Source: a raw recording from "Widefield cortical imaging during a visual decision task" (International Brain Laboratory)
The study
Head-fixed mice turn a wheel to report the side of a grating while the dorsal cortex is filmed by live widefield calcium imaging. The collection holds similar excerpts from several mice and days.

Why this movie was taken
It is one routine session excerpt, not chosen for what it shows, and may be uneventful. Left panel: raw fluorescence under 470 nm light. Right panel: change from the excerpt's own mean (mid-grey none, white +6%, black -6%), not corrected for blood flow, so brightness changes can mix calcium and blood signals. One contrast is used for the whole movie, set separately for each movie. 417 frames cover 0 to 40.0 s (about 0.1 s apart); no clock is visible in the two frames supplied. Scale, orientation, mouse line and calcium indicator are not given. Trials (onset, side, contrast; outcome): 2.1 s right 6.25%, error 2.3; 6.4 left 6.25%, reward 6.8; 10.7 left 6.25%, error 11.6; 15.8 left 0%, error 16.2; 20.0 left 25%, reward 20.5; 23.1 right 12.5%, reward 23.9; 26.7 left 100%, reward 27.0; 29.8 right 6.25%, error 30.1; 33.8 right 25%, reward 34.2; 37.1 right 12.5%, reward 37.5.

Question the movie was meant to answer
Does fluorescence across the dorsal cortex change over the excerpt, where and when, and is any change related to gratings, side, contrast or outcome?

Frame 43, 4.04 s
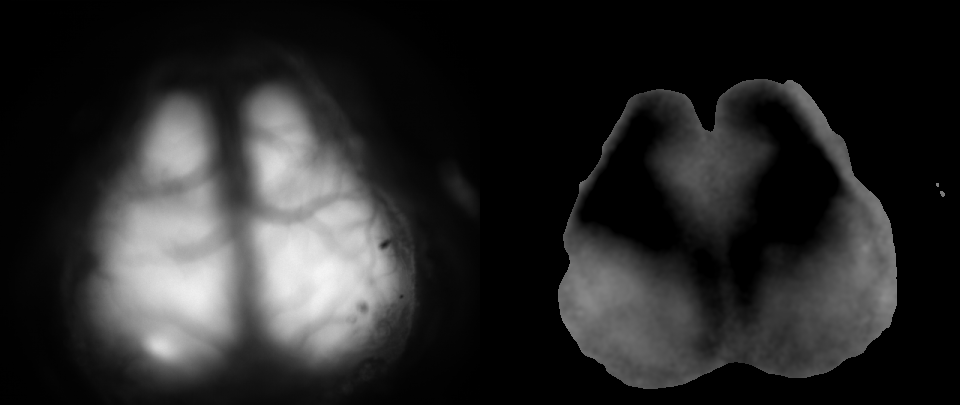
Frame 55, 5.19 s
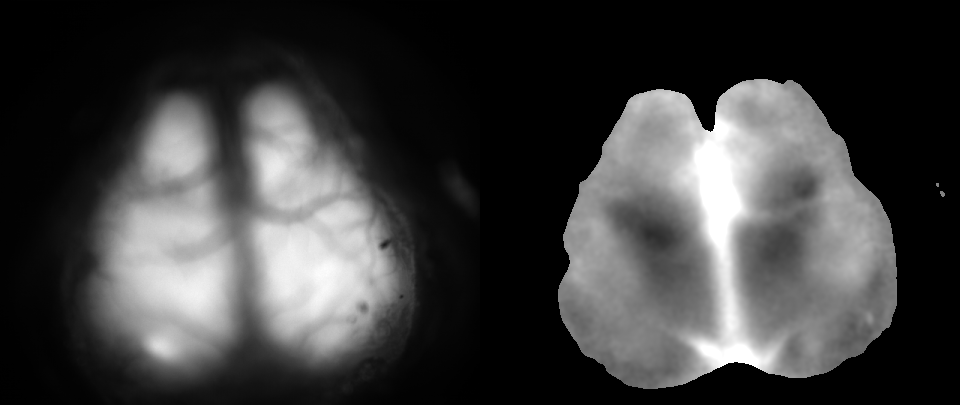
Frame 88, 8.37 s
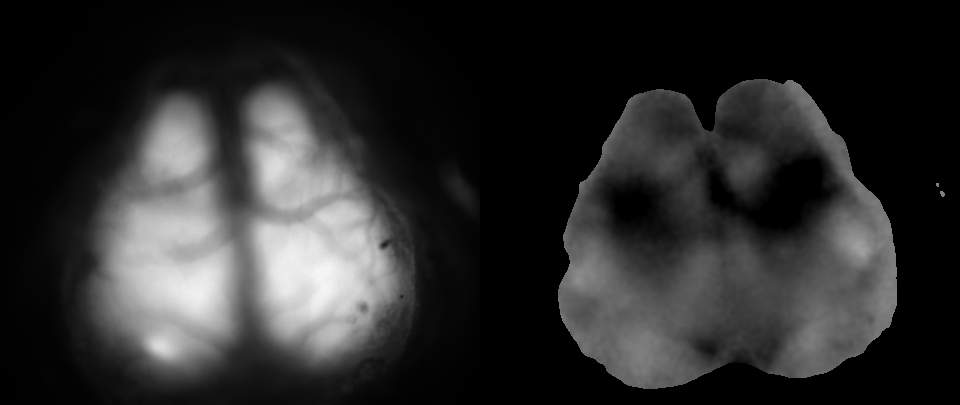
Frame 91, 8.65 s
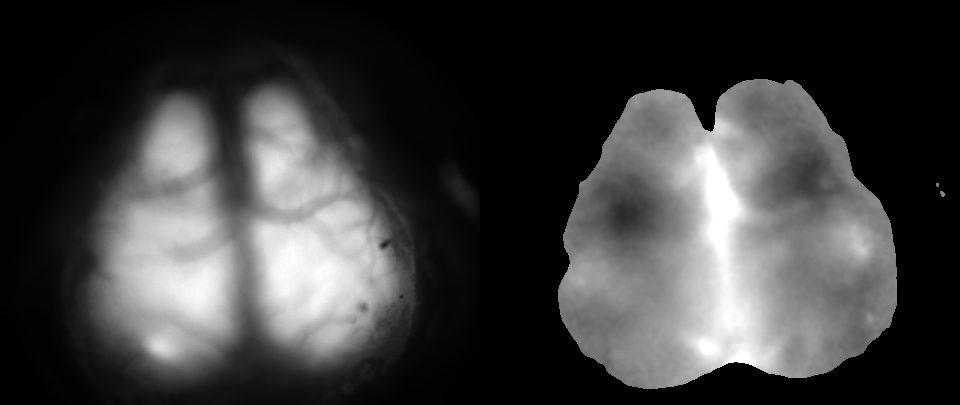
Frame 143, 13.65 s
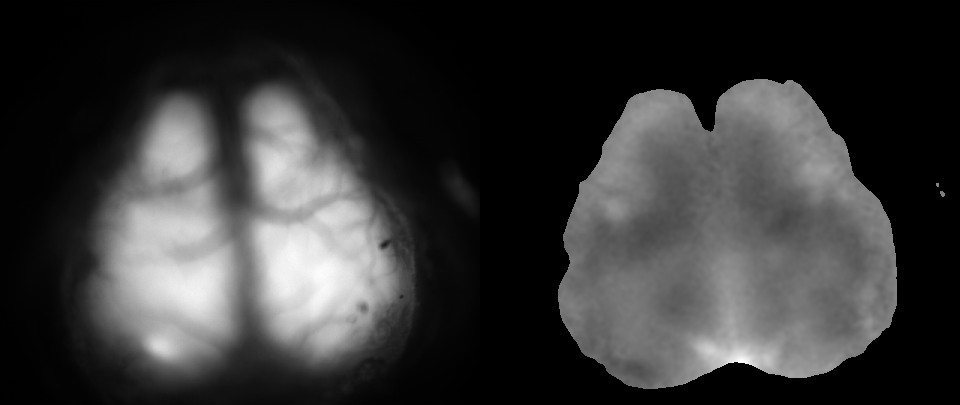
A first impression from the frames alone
The extent of the post-outcome quiet state may differ between errors and rewards. The notes found lows after both outcomes and concluded that they mark settling. Their shape, however, looks different. After three errors (4.04, 17.40, 31.92 s) the low is broad and saturated, and it reaches or joins across the midline. After rewards (8.37, 25.10, 28.56, 35.67-36.54 s) it mostly stays as two separate sensorimotor patches. The error at 11.6 s is an exception, with only a weak, late low at 13.65 s. Inference: after a reward, licking and swallowing may keep frontal-orofacial cortex partly active, whereas during an error delay the animal is stiller and the quiet state spreads. Deeper disengagement after errors, or a different blood response, would look similar.

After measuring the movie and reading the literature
Mouse cortex quiets sooner, not wider, after errors
In one film the brief dimming of a mouse's cortex looked larger after mistakes than after rewards, but in six films from four mice its size did not depend on outcome; instead, the front part of the cortex dimmed about half a second sooner after mistakes, possibly because the mouse was not licking.

The tests that would settle the cause, regressing out licking and movement and correcting for blood flow, cannot be run here. What follows concerns pattern, not mechanism.

After most choices the frontal and sensorimotor cortex of these mice brightens around the outcome and then dims for about a second. The first reader saw broad, midline-crossing lows after errors and separate patches after rewards.

In the main movie three of four errors give the three largest lows, averaging 0.48 of the mask after errors and 0.24 after rewards (p=0.08). The fourth error gives little. One of six rewards gives a broad, fused low at 36.15 s, between two stills offered as patchy examples. Error trials here also began from lower activity, and the fall from that level was no larger (p=0.71).

The claim does not repeat. In five other movies (13 errors, 36 rewards) the low covers 0.12 after errors and 0.18 after rewards (p=0.24). It joins across the midline after 3 of 13 errors and 12 of 36 rewards, and the largest low follows a reward in four of five movies. The midline strip flickers about twice as strongly as sensorimotor cortex in the main movie, so joining is fragile. I read the extent difference as small-sample variation; 17 errors cannot exclude a small effect.

A timing difference does repeat. From 0.5 to 1.5 s, anterolateral cortex relative to posterior cortex is -1.88% after errors and +0.32% after rewards. All 17 errors, in six of six movies, lie below their movie's reward median. The fall is half complete at 0.62 s after errors and 1.04 s after rewards. It survives leaving out the main movie or any mouse, matching for low contrast, using the raw panel, and circular time shifts. It is not absolute: 16 of 42 rewards are also negative. I chose the measure after seeing the main movie.

Missing licking after errors is the likeliest cause, about 60%, and is untested. The pattern is less specific than that account would like: sensorimotor cortex behaves similarly, anterolateral and sensorimotor cortex do not separate (p=0.51), and FD_24's two errors lower the whole cortex. Blood flow, reward signals apart from licking, and the error noise remain open.

In the same task, the International Brain Laboratory reports near-ubiquitous correct-versus-incorrect differences, stronger for reward and tied to licking (PMC12408349). Only the cortical map of the earlier frontal fall is left over, and it is expected from that work. Interest is low.

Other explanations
A. Wider, deeper quiet state after errors (first reader): main movie leans this way (p=0.08), the other five do not; about 8%.
B. Deeper disengagement after errors: depth does not differ (p=0.94) and posterior cortex is not lower after errors pooled (p=0.21). Against this, FD_24 is lower everywhere after its 2 errors (posterior -0.89 v +0.44, p=0.02). About 7%.
C. Blood-flow difference: not excludable without the violet channel. Half-fall at 0.6 s is early for vascular dilation (established knowledge), but the later trough may contain it. About 13% as main cause of the timing effect.
D. Reward or prediction-error signal apart from licking, or error noise, timeout and remaining stimulus lifting posterior cortex: about 20% together. The posterior rise is seen in FD_36 on 11-30 (1 error) and 11-29 (p=0.017), not in the pooled data.
E. Less activity before error outcomes in the main movie (1.11 v 3.11, p=0.004): the other five do not differ (p=0.56). In the main movie the fall from outcome level is no larger after errors (-4.13 v -3.65, p=0.71), so E may explain its deeper error lows.
F. Display saturation: exaggerates the look at 4.04, 17.40 and 31.92 s; the timing effect is present in the raw panel.

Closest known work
Nearest: PMC12408349 (opened, passages). Same task; near-ubiquitous response to reward or its consumption, MOp among sensitive cortices, licking-linked oscillation absent after negative feedback. Differs: Neuropixels, mainly 0-200 ms. Left over: only the 0.5-1.5 s cortical map of the earlier frontal fall, an expected consequence.
PMC12408363 (opened, passages): IBL widefield, about prior, not outcome.
PMC7758730 (opened, passages): widefield wheel task; pre-stimulus 3-6 Hz state follows engagement rather than correctness; not post-outcome level.
PMC8324299 (opened, passages): widefield wheel task; widespread movement activity; no post-feedback map in the passages read.
PMC7332290 (opened, passages): predicts correct v incorrect trials from regional calcium including ALM; different task.
PMC11753378 (opened, passages): two-photon cortical prediction-error neurons argued not to be licking; different signal.
PMC6859494, PMC8285666 (listing only): orofacial cortex and licking.

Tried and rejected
Area thresholds -2 to -5%: none separates outcomes over six movies. Midline joining: no difference. Frontal cover: main movie only (p=0.04 v 0.75 in the other five). Anterolateral minus sensorimotor, 1-2.5 s: no difference (p=0.51). In other2 the anterolateral level itself does not differ (-1.18 v -1.08, 1 error); its effect comes from posterior cortex. Single-movie tests of anterolateral minus posterior reach p<0.05 in only 3 of 6 (main, other3, other5). Low-contrast trials without the main movie: half-fall time p=0.066, though anterolateral minus posterior keeps p=0.0005.
The anterolateral measure was designed after seeing main-movie frames 34-39 and is one of about 30 tried, without correction; the other five movies were measured in the same pass. Trials, not mice, are the unit (4 mice).
Data preparation: the change panel uses each excerpt's own mean, which shifts both outcomes alike and cannot make a within-movie difference, but it does affect the below-mean and area measures; half-fall time avoids this. 40 s excerpts give 1-5 errors per movie. Lack of blood correction could shape the troughs and the midline. FD_21 04-25, FD_24 06-06 and FD_28 were not opened (five-movie limit).

